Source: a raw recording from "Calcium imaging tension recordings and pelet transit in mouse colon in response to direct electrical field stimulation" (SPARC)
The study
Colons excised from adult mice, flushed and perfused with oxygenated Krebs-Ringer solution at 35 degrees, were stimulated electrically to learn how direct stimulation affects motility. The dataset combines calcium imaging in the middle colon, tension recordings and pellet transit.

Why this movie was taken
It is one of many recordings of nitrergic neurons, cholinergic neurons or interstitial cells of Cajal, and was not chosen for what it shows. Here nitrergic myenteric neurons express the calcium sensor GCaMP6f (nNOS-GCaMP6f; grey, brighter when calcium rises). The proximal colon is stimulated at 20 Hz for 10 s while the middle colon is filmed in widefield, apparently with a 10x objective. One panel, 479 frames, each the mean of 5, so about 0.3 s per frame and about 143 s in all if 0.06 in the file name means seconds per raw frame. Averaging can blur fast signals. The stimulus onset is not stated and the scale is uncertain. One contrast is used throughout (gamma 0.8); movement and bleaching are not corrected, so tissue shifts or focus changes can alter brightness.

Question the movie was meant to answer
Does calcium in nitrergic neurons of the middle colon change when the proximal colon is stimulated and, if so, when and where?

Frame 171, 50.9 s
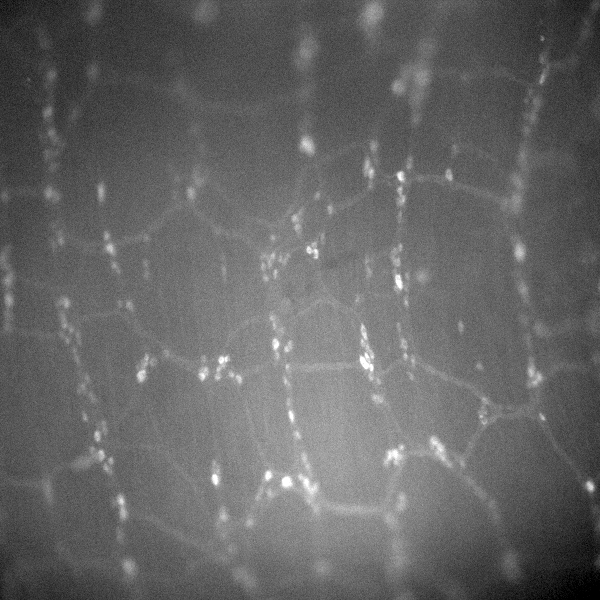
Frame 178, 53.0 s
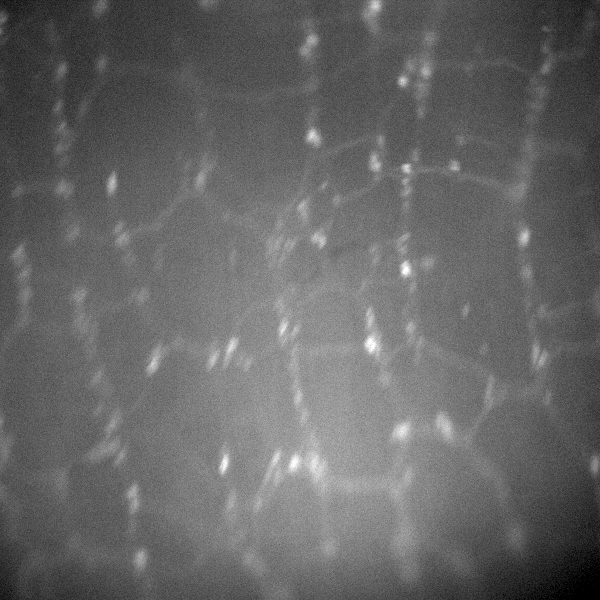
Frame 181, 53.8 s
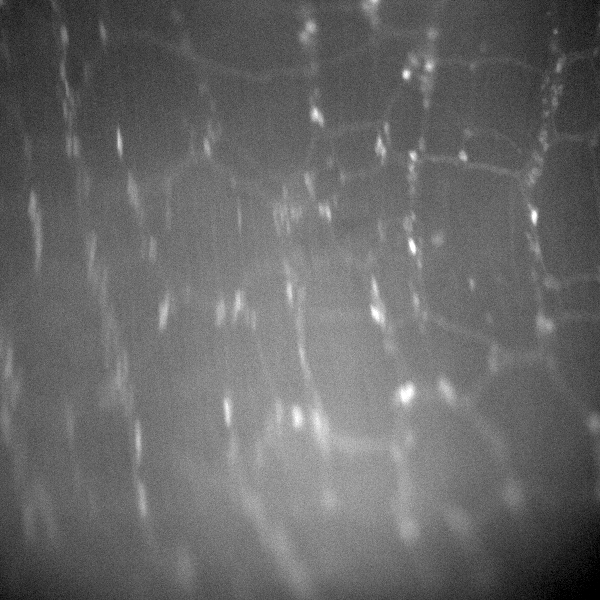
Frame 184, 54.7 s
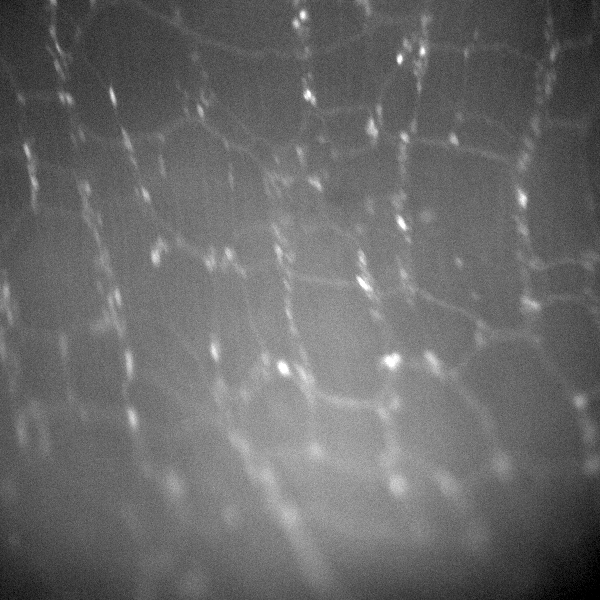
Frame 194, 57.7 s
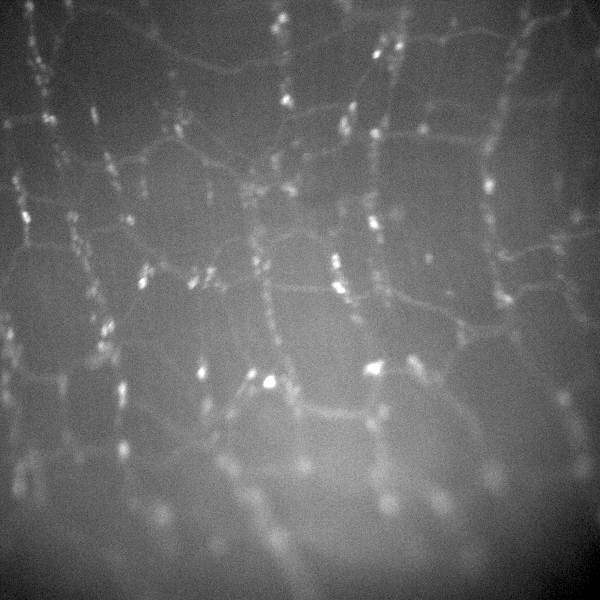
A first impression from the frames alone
Twice, falling nitrergic calcium comes just before a large movement. The broad signal collapses at about 49 to 51 s and the wall lurches at about 52.5 s. The selected neurons then fade from about 66 to 71 s, while the wall is nearly still, and the second large movement starts near 71.2 s. Both orders fit withdrawal of inhibition permitting contraction. The first fall is probably set by the end of the train, but the second is not obviously tied to any stimulus, so it may be internally generated. Two events cannot show causation, and defocus hides the third.

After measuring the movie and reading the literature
Calcium falls before gut movement; cause untested
In four of four recordings of inhibitory gut neurons, calcium fell from its stimulated level before a large wall movement, but the delay varied nearly fourfold and one recording of excitatory neurons showed the same order, so the fall cannot be called the trigger.

What is untested comes first. The recordings contain no tension trace, stimulus marker or nitric-oxide manipulation, so whether falling nitrergic calcium causes contraction cannot be decided here.

The first sequence is seen. In the main movie, nitrergic calcium steps down at frames 167-169 and rapid movement begins at frame 177. A slow creep began near frame 163, before the step. A fall precedes large movement in 4 of 4 nitrergic movies, but also in the 1 cholinergic movie. The half-fall-to-movement lag is 8, 23, 9 and 30 frames in the nitrergic movies, while movement onset itself spans only frames 168-178. Movement is therefore more tightly grouped than the fall, as expected if it follows the stimulus. Against my reading, two movies show a further small drop just before movement, so release from inhibition at stimulus offset remains possible. The interstitial-cell movie moves earlier in frames, on a different time base, and cannot be aligned.

The second sequence is weaker. Median brightness of 111 tracked cells falls 9% before the second movement, while 15% of cells rise by more than 5%. I tested regression to the mean by classing cells on independent frames: 32 of 43 elevated cells fell by more than 5% (median 17%), against a 5% median fall in 45 unelevated cells. So there is a selective fade plus a probable shared optical drift. The wall was already sliding by about 8 pixels, and elevated cells had not returned to baseline. Forty-seven of 111 had brightened after the first movement, resembling published 'on' cells; their identity is inferred.

One other movie, 0610, tests the second sequence. All its tracked cells together were flat before a large second movement. However, 7 of 12 elevated cells fell by more than 5%, with a median fall of 7%. I first called this a clean counter-example; it is not.

Wall movement was lower during the stimulus than before it in 4 of 4 nitrergic movies, but also in the cholinergic one. Averaging five frames cannot create these lags, but widefield focus shifts can imitate part of the second fade.

The nearest paper opened, PMC11937701, probably from this group, describes contractions after proximal stimulation ends, nitrergic cells that stop or start with contractions, and the disinhibition idea. It also finds that nitric-oxide block raises contraction frequency. PMC4639702 saw both nitrergic patterns earlier. What remains new is only a variable lag in four movies and a small selective fade in one, with weak support in a second.

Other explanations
1) Withdrawal of nitrergic inhibition permits contraction: about 25% as a contributor to event one, about 12% as what times event two. For: order in 4 of 4 nNOS movies; mean inter-frame movement was lower during the train than before it in 4 of 4 nNOS movies (0.82 to 0.33, 0.16 to 0.04, 3.33 to 0.82, 5.89 to 0.37 px); elevated cells fell before movement two in main (32 of 43) and modestly in 0610 (7 of 12). Against: lag 8-30 frames; ChAT has the same order and the same quieting (3.23 to 1.05); all 0610 cells together are flat before movement two; main elevated cells remain above baseline; published NO block and nitrergic silencing raise CMMC frequency (spontaneous complexes, not post-EFS ones). Missing test: extend nitrergic firing or block NO during EFS with tension; cannot be run here.
2) Focus or sliding makes the second fade: about 25% as main cause. For: unelevated cells also drop 5%, wall slides 8 px, sharpness proxy drifts, mean declines 0.316 to 0.305. Against: elevated cells fall 17-20% in independent-class tests.
3) Wall relaxation or stretch drives the fade: relaxation ends at about 66 s, when the fade starts; not separable.
4) Coincidence of slow decay and recurring movement: movements recur repeatedly after 72 s; likely for event two.

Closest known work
PMC11937701 (opened, passages): same preparation, stimulus and cell type; post-EFS contractions, on/off nitrergic cells, the disinhibition idea; L-NNA increased CMMC frequency without loss of amplitude or propagation, and nitrergic silencing raised frequency but impaired distal propagation in 6 of 8. Left as new: only the measured fall-to-movement lag after EFS (8-30 frames in 4 movies) and the partial fade of elevated cells before a second movement.
PMC4639702 (opened, passages): nNOS-GCaMP3; at spontaneous CMMC onset some nitrergic cells are silenced and others activated. Differs: no EFS offset.
PMC6416298 (abstract read; opened for a term search with no match): NO tonically suppresses ICC calcium and contraction in proximal colon; no nitrergic imaging of this order.

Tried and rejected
My first draft said a second movement in 0610 came without any calcium fall. That holds for all tracked cells (0.999) but not for the elevated subset (12 of 72 matched cells; 0.93, 5 of 12 fell >10%; 38 unelevated cells 1.03), so it is withdrawn as a clean counter-example. That subset was selected on the same frames used as reference, so regression to the mean can contribute. My draft also said Kit movement began at the same nominal time; it begins at frame 152, and that claim is withdrawn. Whole-field mean as a calcium measure: rejected (rises with contraction). Tracking after about frame 245: unreliable (match score about 0.65-0.75). 0209 has a brief ~12% dip at frames 32-34 that recovers before movement at frame 40. Projection and processing: there is no z-projection by us, but widefield imaging sums depth, so focus can mimic falls; 5-frame averaging blurs fast events and limits order to about 0.3 s, but cannot create lags of 8-30 frames; creep-versus-fall order (about 4 frames) is near that limit. The excerpt is one trial per movie. Contrast scaling is fixed within a movie, so it cannot create a fall; up to 0.3-0.5% of pixels saturate in the four comparison movies, which can clip peaks. Absolute seconds are nominal: rise-to-step is about 12.5 s for a stated 10 s train.

